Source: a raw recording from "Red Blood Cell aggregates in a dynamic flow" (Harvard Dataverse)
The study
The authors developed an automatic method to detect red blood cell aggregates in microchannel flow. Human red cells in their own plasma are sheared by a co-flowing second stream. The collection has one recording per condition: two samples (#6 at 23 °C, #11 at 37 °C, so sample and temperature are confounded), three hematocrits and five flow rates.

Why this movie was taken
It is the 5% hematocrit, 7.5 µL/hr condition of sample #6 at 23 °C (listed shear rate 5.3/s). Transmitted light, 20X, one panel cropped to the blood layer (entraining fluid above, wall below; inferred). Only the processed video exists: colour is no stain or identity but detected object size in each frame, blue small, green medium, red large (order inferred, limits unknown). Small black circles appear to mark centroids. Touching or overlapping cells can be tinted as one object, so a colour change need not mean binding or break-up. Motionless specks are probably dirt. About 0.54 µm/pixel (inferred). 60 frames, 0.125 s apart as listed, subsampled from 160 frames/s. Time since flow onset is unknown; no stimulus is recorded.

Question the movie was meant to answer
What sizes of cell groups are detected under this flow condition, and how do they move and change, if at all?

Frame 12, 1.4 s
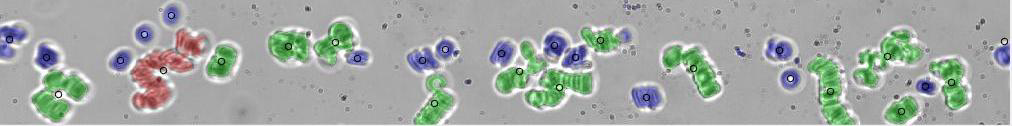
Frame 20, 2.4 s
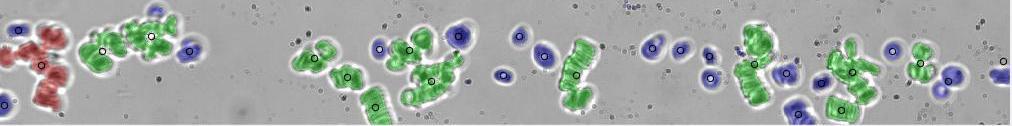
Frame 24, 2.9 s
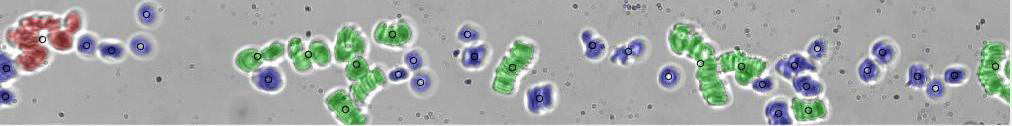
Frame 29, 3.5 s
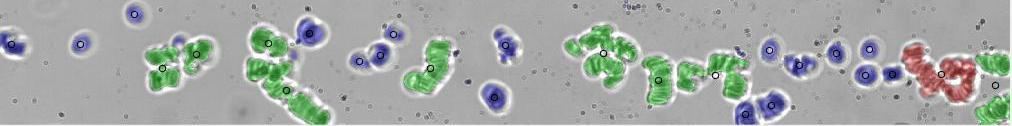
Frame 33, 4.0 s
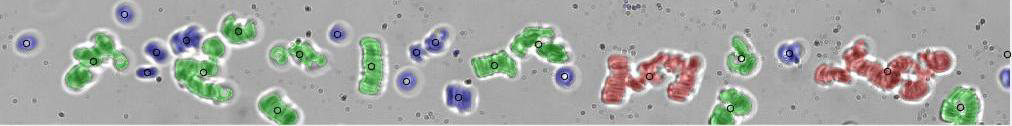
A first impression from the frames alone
One short rouleau seems to flip with a steady rhythm, about one side-on view every 1.3 s. Frames: I can follow what looks like one object at near-constant speed. It is square and ridged (discs edge-on) near 1.3-1.4, 2.4-2.9, 4.0-4.3, 5.3-5.4 and 6.5-6.6 s. It is smooth and round (discs face-on) between these times and at 7.1-7.4 s. The notes treat ridged-to-smooth changes as isolated tumbles, not as a rhythm. Inference: turning from ridged to round tips the stack axis out of the image plane, which the visible wall-to-centre shear cannot do alone, so there must be shear through the channel depth. Established: a particle of aspect ratio near 1 turns once per about 4π/shear rate. Two side-on views per turn give about 2.6 s per turn and a depth shear near 5/s, several times the roughly 1/s lateral gradient. The rhythm appears to continue through its contact with the long stack at about 1.9-2.5 s, so that contact passed little torque. Identity during that contact is the weakest link.

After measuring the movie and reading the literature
A short red-cell stack tumbles end over end
One compact stack of red blood cells near the channel side wall shows its edge and then its face in turn about every 1.3 seconds as it drifts, most likely because it is turning over in fluid that moves at different speeds at different depths.

What could not be tested comes first. No speed profile through depth exists for this recording, so the cause is inferred. Neither other movie gave a usable comparison. Within this movie I followed eight compact stacks; only one, the target, has a statistically steady rhythm.

For that one object the observation holds. Tiled frame by frame it is the same stack from f8 to f60, including its contact with a long stack at f16-21. It is ridged near f12, 22-23, 34, 43-44 and 53, and round between. The ridges were judged by eye: a gradient score, brightness, squareness and width were not significant. Outline area does follow the cycle, at 10.3-10.6 frames (1.3 s) for three thresholds (p 0.026 or less). A step in the lower edge changes side between successive ridged views, 4 of 4 times, the first time weakly, and so repeats after about 23 frames. A solid body turning end over end would do this. Focus change alone would not; a wide swing and return is not strictly excluded.

Other stacks are mixed. Stack c looks round at f44 and f57, and its projected axis advances one way throughout, but its edge step repeats every half-turn instead of alternating. Stack f looks round about every 8-9 frames. Stack e never looks round in 41 frames; it swings from side to side. These fit different orbits in shear that is partly through depth and partly lateral, by inference. They do not show one common rhythm.

The likely cause is ordinary. The channel is 60 µm deep, so depth shear must exist, and the target is slower than the fastest objects at its lateral position. The period needs about 4.3-4.9/s of total shear; a simple depth profile gives 2.5-4/s, so agreement is rough. The reader's lateral gradient of about 1/s mixes depths; near the wall it is about 1.9-2.5/s, so depth shear is about twice it, not several times. The listed 5.3/s is an in-plane slope. That contact passed little torque is untested.

The raw data are projections through depth, with tinted overlay, a cropped field and 8 frames/s. Projection is what makes turning look like a shape cycle. Overlap with neighbours removed about a fifth of the frames, and the centroid circle spoils ridge scores. Re-segmentation at three thresholds keeps the area and step cycles, so the overlay did not create them.

The nearest paper opened, PMC8767062, describes rigid tumbling of single cells near a bottom wall in the same viewing geometry. What is left is one timed example in a stack, and a caution about projected size.

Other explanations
1. Different objects linked: under 3%; frame-by-frame tiling shows one object.
2. Focus change alone: about 4%. Area and the sign of the outline step change in order, which defocus does not give; depth of field is 4 µm, so focus may add to ridge visibility.
3. Rocking: a swing between side-on and face-on only does not predict the sign changes. A swing through 180 degrees and back is not excluded in the target, because the sense of rotation in depth is invisible. In stack c the one-way advance of the axis argues against it. About 6%.
4. Cells rearranging within the stack: about 5%; a similar stepped outline returns, but not identically.
5. Mainly lateral shear with an oblique axis: lateral shear (1.9-2.5/s) is not negligible and contributes; as the main driver about 5%.
6. Overlay and colour coding: outlines were re-segmented on the least-tinted channel at three thresholds; not the cause.
7. Wrong frame interval or scale: changes seconds and µm, not rotation relative to velocity gradient per frame.

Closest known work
PMC8767062 (opened in passages) is nearest: single red cells near the bottom wall tumble or flip-flop as rigid bodies at 1-3/s, viewed along the flow gradient with vertical shear. Same geometry and motion; differs in using single cells in a viscous medium. Left as new: only a timed example in a compact stack in plasma.
PMC6053157 (opened in passages): same laboratory and channel design; tumbling mentioned generally, rotation not measured in the passages read.
PMC8830520 (not opened; listed): generalised Jeffery orbits for red cells, simulation.
Goldsmith's work on rouleaux rotating in tube flow is recalled from memory; a search did not return it, so it is a lead only, and it may already cover this.

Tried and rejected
Raw gradient anisotropy: no rhythm, and it does not separate visibly ridged from round views because edges and centroid circles contaminate it. Interior brightness: period not significant over the whole track, nor from f22 (p 0.17). Grating-angle fit: unreliable. Squareness and width: right period but not significant. Mirror reversal as a general rule: holds in the target, fails in stack c. Same-rhythm test in 7 other stacks: none significant; a, b, d and g are short, and a, b, d and e are cut by the crop edge at times. Automatic tracks in 5H_Q5_6 too short; hand-picked object there not a control.

